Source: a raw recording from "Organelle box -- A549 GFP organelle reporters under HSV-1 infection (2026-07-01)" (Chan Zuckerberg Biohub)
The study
Live A549 human lung adenocarcinoma cells, each well carrying one GFP-tagged organelle marker, are filmed uninfected or infected with mCherry-tagged herpes simplex virus 1 at MOI 3, on a spinning-disk confocal.

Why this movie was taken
It is one field of the uninfected control (well A3, 9 fields; the infected well B3 has 16), part of a collection comparing organelle markers with and without virus. Nobody chose it for what it shows, and it may be uneventful. Top left: GFP-SLC3A2, a plasma membrane marker, as a maximum projection that may not span the cells' whole depth. Top right: label-free phase, one plane. Bottom left: the virus's mCherry channel, one plane; no virus was added here. Bottom right: Hoechst (DNA), one plane. There are 7 frames, at 0, 3, 6, 9, 12, 15 and 18 h after virus was added to the infected wells; 0.351 µm per pixel. Cells can move, divide or detach unseen between frames. Contrast is fixed, with gamma 0.7 for fluorescence, and the brightest parts can saturate. Bleaching, drift and focus are uncorrected. Fields of one well may overlap and are not independent replicates.

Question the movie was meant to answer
Without virus, how do the membrane marker, cell shape, cell number and nuclei look over 18 h, as a baseline for the infected well?

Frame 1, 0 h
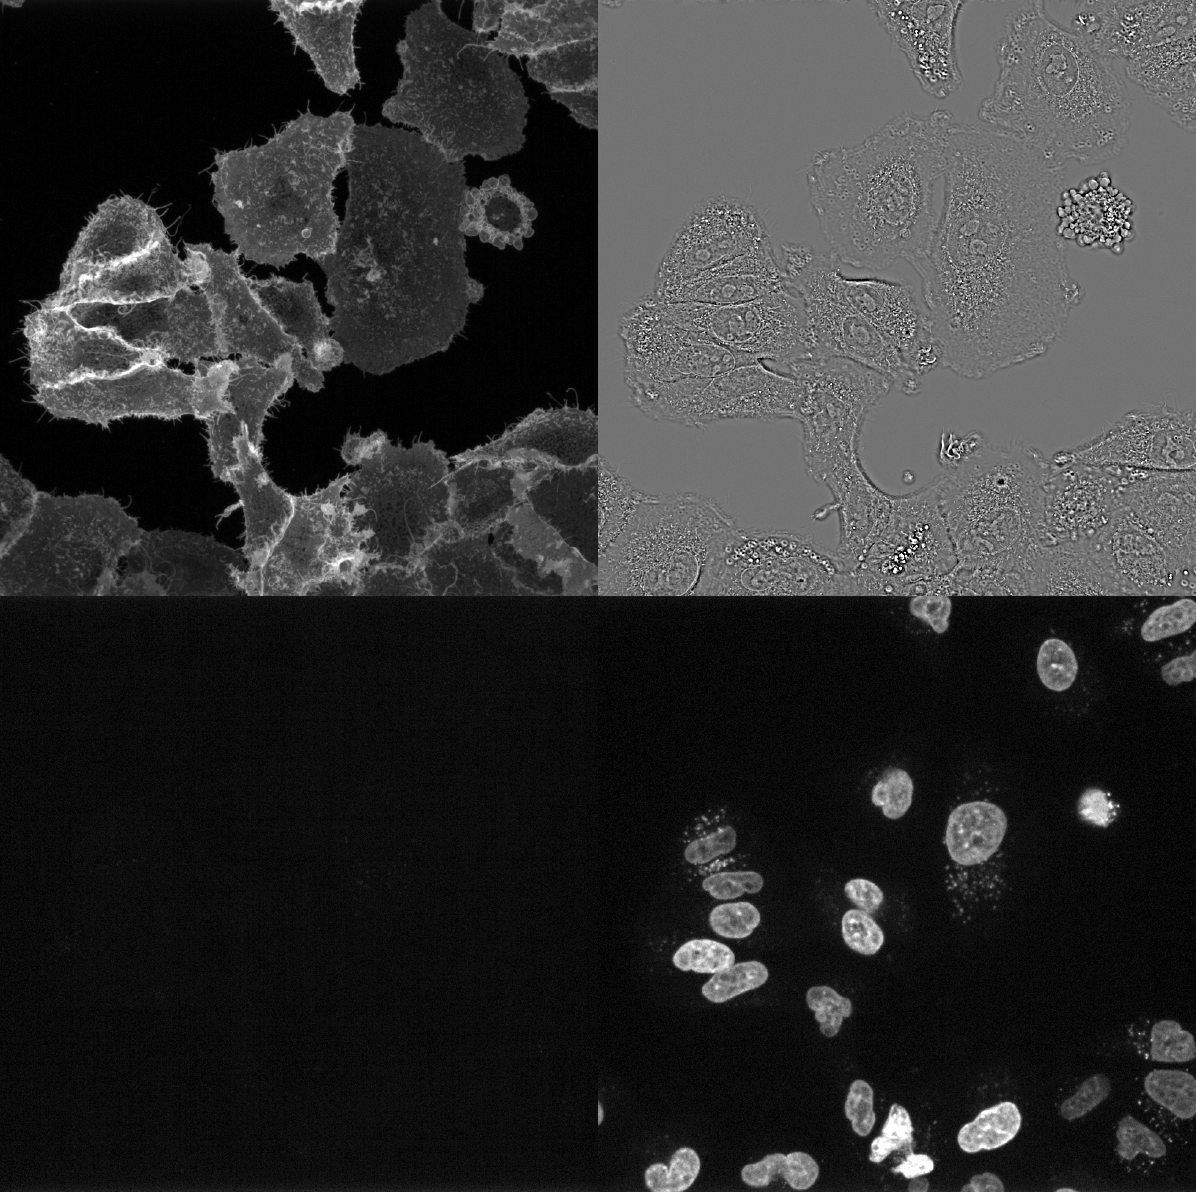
These A549 cells are adherent, epithelial-like lung carcinoma cells that spread on the substrate, join neighbours and divide when space and nutrients allow. SLC3A2 (CD98 heavy chain) is known to carry amino-acid transporters such as LAT1 to the surface and to associate with integrins (PMC10562705), so its GFP tag outlines the membrane. The control asks how that membrane, cell shape, number and nuclei change over 18 h without HSV-1.

At the start the culture is subconfluent, with cohesive islands covering about 60% of the field. SLC3A2 covers the cell surfaces, including fine protrusions that are probably microvilli, filopodia or retraction fibres, and is strongest at many contacts, where two membranes meet and stand upright through the projection. The cells are heterogeneous: one very broad, flat cell has dim SLC3A2 and an unusually large nucleus, possibly polyploid, although its dimness could reflect either low expression or thin spreading.

Most nuclei are intact, some lobed. Two are abnormal. One rounded cell is covered in SLC3A2-lined blebs around a single bright, compact DNA mass; apoptosis, severe stress and a blebbing mitosis all fit. In the lower sheet, a spread cell loaded with refractile granules has very bright DNA in two angular lobes. Hoechst puncta beside some nuclei may be dye in lysosomes or mitochondrial DNA. The mCherry channel is nearly empty, and nearly all its faint specks lie over Hoechst-stained structures, so they are probably autofluorescent granules, as expected without virus.

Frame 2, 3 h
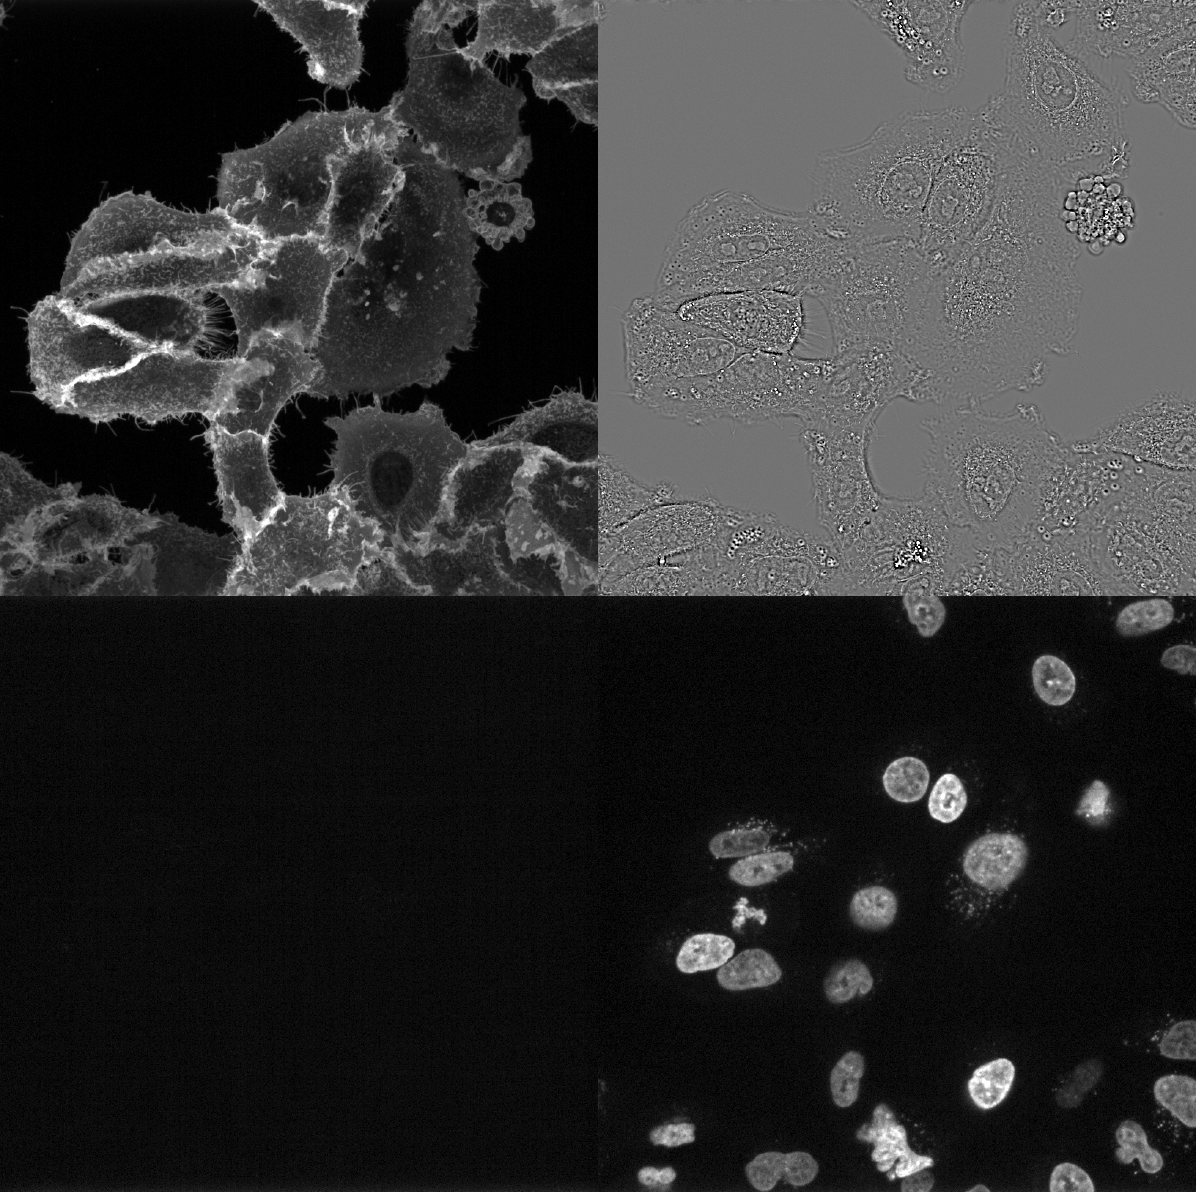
The culture is cycling and moving, as healthy A549 cells should. In the island, one cell whose nucleus was intact at 0 h now has condensed, irregular chromosomes with no smooth nuclear outline, so it is in mitosis, probably prometaphase. It has pulled back from one neighbour, leaving SLC3A2-lined retraction fibres across the gap. In other cells, this rounding comes from adhesion disassembly and cortical actomyosin tension, while the fibres keep a hold on the substrate. In the lower sheet, a lobed nucleus has been replaced by two small, compact ones side by side, most likely daughters of a division between frames.

A small cell with strong SLC3A2 at its ruffled edge has wedged beside the very broad cell, probably after migrating from the adjoining cluster, because the local nuclear count is unchanged. The blebbed cell still has one DNA mass after 3 h, which argues against mitosis, but that mass has not fragmented, so stress and early apoptosis both stay open. The two bright lobes in the granule-laden cell now form one larger, deeply grooved nucleus, a change in nuclear shape and not a division. No virus-like mCherry signal has appeared; its faint specks have largely faded while Hoechst puncta remain, as bleaching autofluorescence would.

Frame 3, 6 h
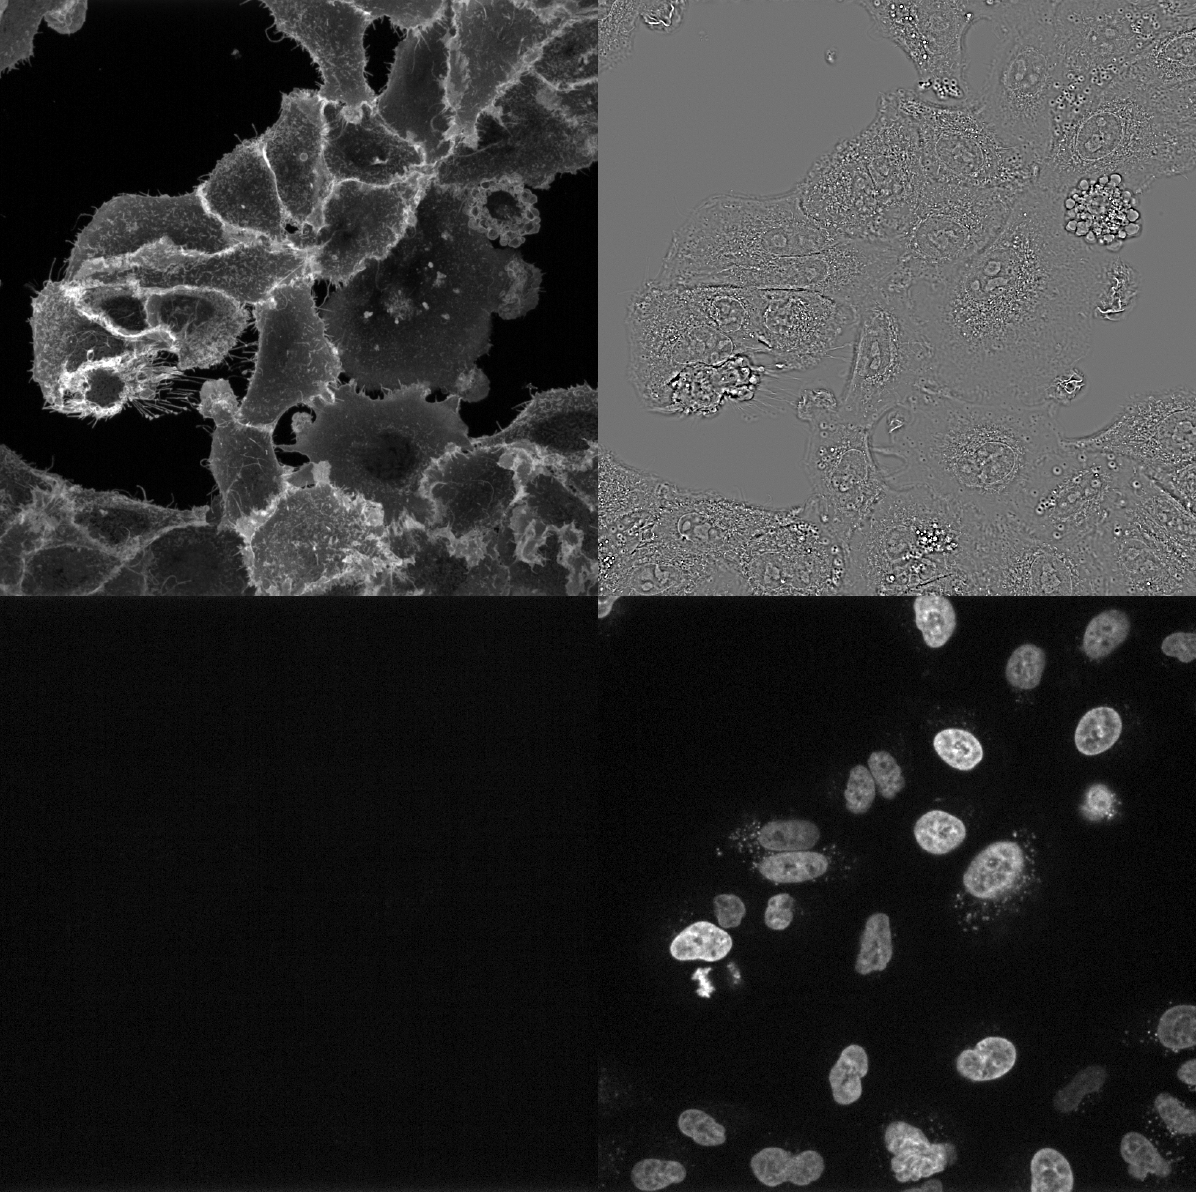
Proliferation is now clearly the main activity here. The mitotic cell from 3 h has divided: two small interphase nuclei lie where its chromosomes were, and its daughters have respread with an SLC3A2-lined contact between them, so it has separated its chromosomes and begun restoring adhesion within 3 h. Its lower neighbour has entered division, rounding up with retraction fibres and carrying two separate condensed DNA masses. This is probably anaphase or telophase; their unequal brightness may mean a tilted spindle, though missegregation is possible.

A round nucleus in the upper island has probably divided too, since two smaller, dimmer nuclei sit side by side near its place and the local count is up by one. The compact lower-sheet pair has enlarged and separated, supporting the division inferred at 3 h.

Cells have also spread to close gaps between islands, joining the upper cluster. Some newcomers crawl in: one cell is entering past the upper-left edge, and an added nucleus in the upper cluster is probably another immigrant, so not every new nucleus comes from division. The blebbed cell keeps one small, unfragmented nucleus. That excludes an ordinary mitosis without showing apoptosis. The mCherry channel stays empty.

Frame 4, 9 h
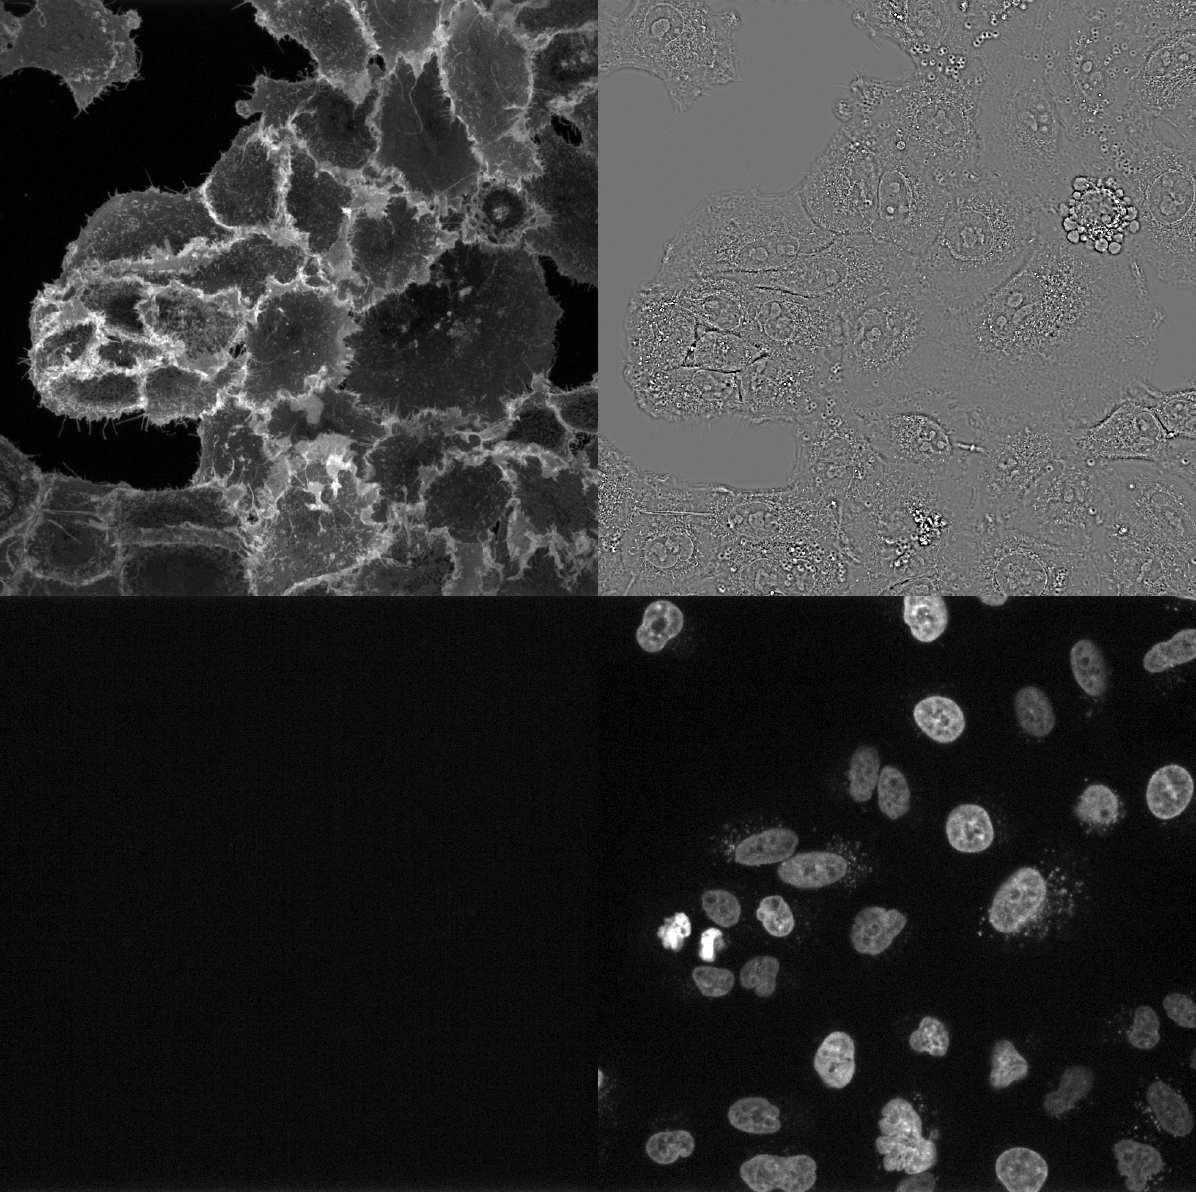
Division continues through the same island, now with a third cell. The large, bright interphase nucleus beside the 6 h mitosis, whose brightness would fit replicated G2 DNA, has given way to two very compact Hoechst masses, probably late anaphase or telophase chromosomes. The 6 h mitosis has finished: below them lie two interphase nuclei of similar size and brightness, so the earlier imbalance more likely came from spindle tilt than gross missegregation. Crowded small cells outlined by SLC3A2 replace the retracted cell, and its fibres are mostly gone, showing adhesion re-forming after division.

Below the very broad cell, a lobed nucleus has been replaced by two smaller ones with about half its Hoechst signal each, and phase shows a thin strand between their cells, perhaps a midbody bridge. At the right edge another round nucleus has become two of about half its signal, with bright dots at the cells' new contact. The upper-island pair has enlarged, supporting its inferred division.

Spreading cells have closed more of the central gaps. The blebbed cell has changed too: its compact DNA has relaxed into a rounded, interphase-like nucleus, up from about 95 to 160 µm² in 3 h and with a dark spot that is probably a nucleolus. That is the reverse of apoptotic condensation and suggests recovery from stress, although its rim is still vesiculated. mCherry remains empty.

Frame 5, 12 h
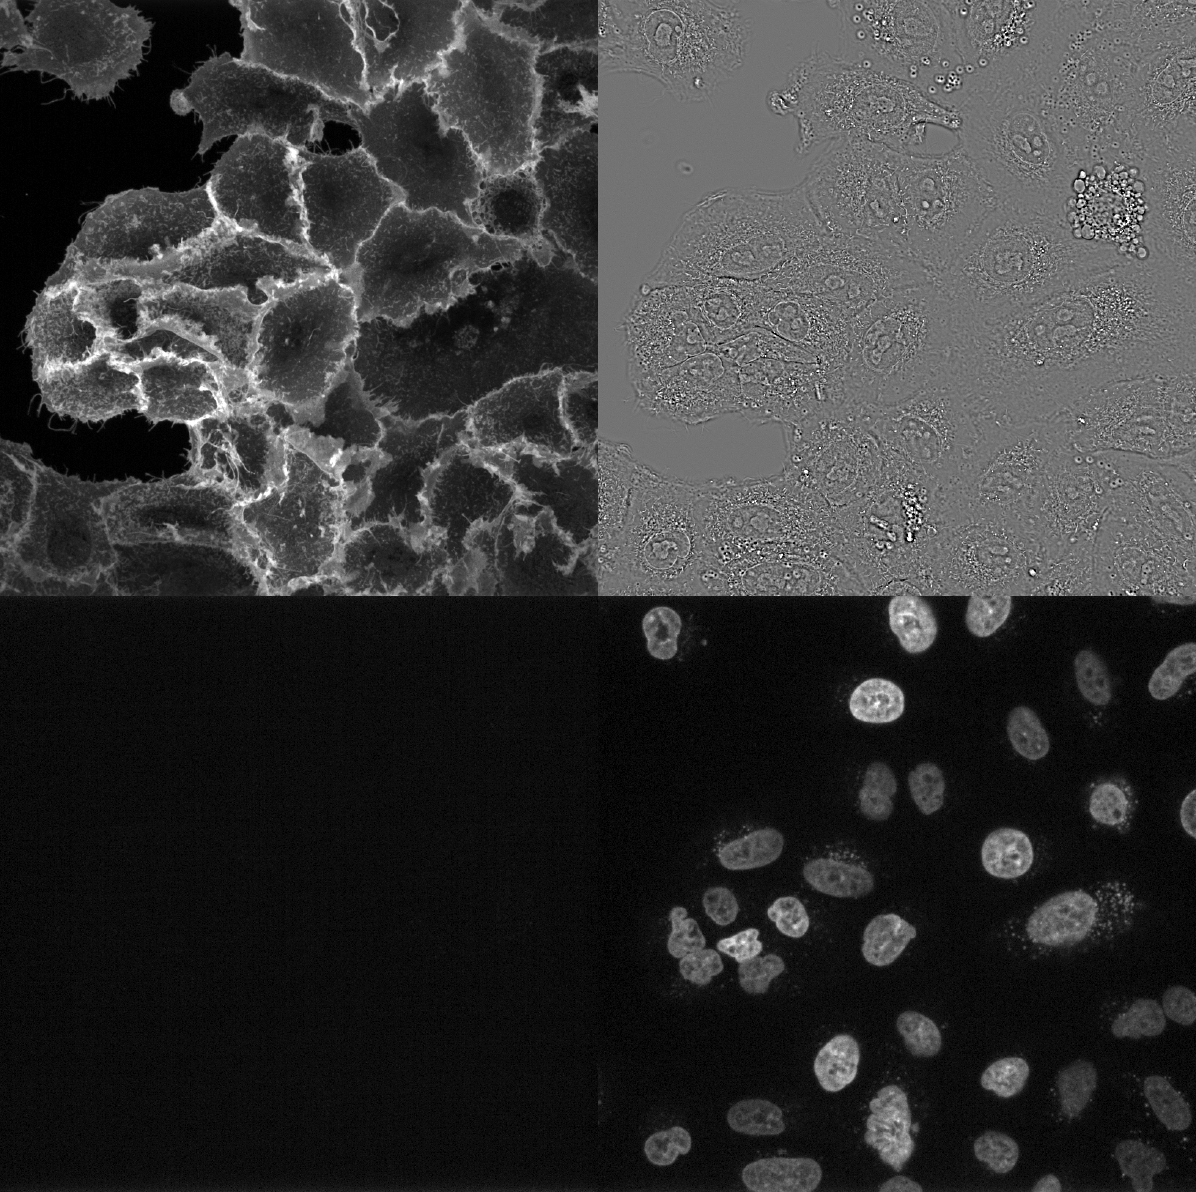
No cell is visibly in mitosis now, and recent daughters are re-forming nuclei and flattening back into the sheet. The two condensed masses of the island's third division have become interphase nuclei, one brighter and more compact, the other lobed with a bud. Six nuclei still occupy that cluster, so this was one division seen twice. The bud could be a nuclear deformation or a minor segregation error. Below the broad cell, the inferred daughters' nuclei have enlarged and their connecting strand is gone, fitting abscission. A large nucleus at the lower edge has probably divided, since the nucleus near its place carries about half its Hoechst signal, though its possible sister could have entered the field.

An upper-sheet cell has migrated roughly 20 µm into open substrate, stretching its SLC3A2-lined rear and opening a gap. Beside the large nucleus, Hoechst puncta now cluster where phase shows granules, favouring lysosomes over mitochondrial DNA. The formerly rounded, blebbed cell has respread: SLC3A2 outlines a polygonal cell touching its neighbours, and its nucleus is smooth, interphase-like and about 170 µm². Rounded vacuoles still ring its margin, but spreading and adhesion argue against apoptosis. mCherry stays empty.

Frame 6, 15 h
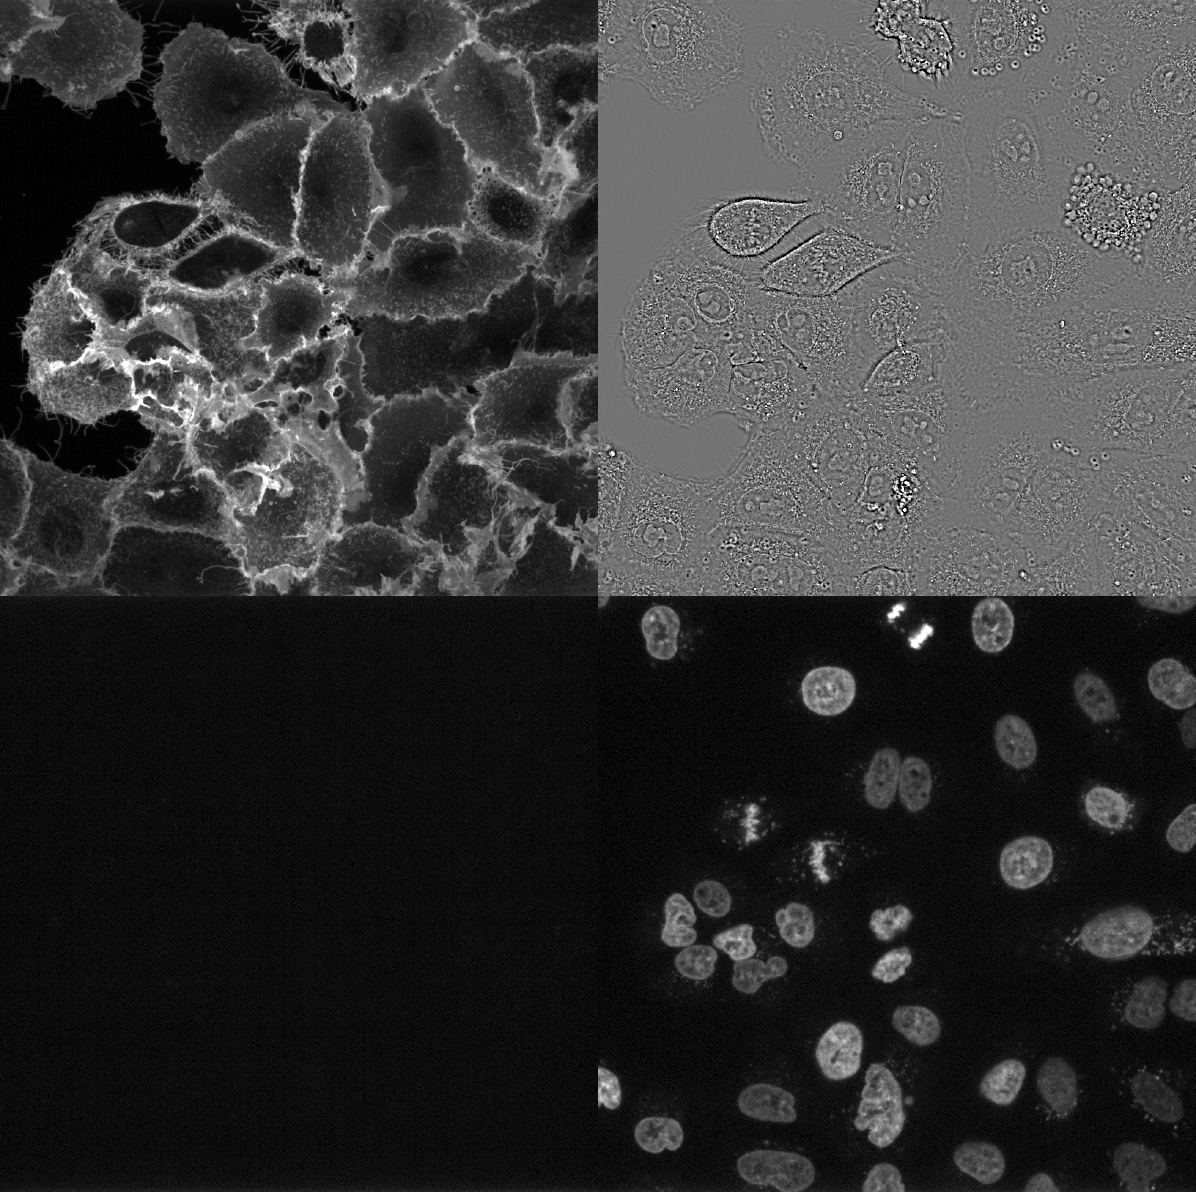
Division has surged again, with four mothers from 12 h now in or just past mitosis, so the 12 h lull was probably sampling rather than arrest. Two neighbours atop the island have aligned their chromosomes into metaphase plates and drawn in their edges, leaving dense SLC3A2-lined retraction fibres. Their dark interiors probably reflect tall cells exceeding the projection rather than lost marker. Both plates lie within about 15° of perpendicular to the cell's long axis, placing the spindle along it, as adhesion and shape cues do in other cells (PMC7521479). Hoechst puncta are scattered around the plates, fitting dispersed lysosomes.

At the upper edge, a bright nucleus has become two separated anaphase or telophase masses. Beside the island, another has become two compact, textured daughter nuclei.

The upper-sheet migrant has moved on and respread, while cells behind it have closed the gap. The budded nucleus from the island's third division has widened into a bilobed shape without a narrow neck, favouring deformation. A different nucleus, a daughter of the 6 h mitosis, now carries a lobe on a narrow neck, so crowded daughters here often remodel their nuclei. The once-blebbed cell stays spread, with an interphase-like nucleus and vacuoles at its margin, so it has survived. mCherry stays empty.

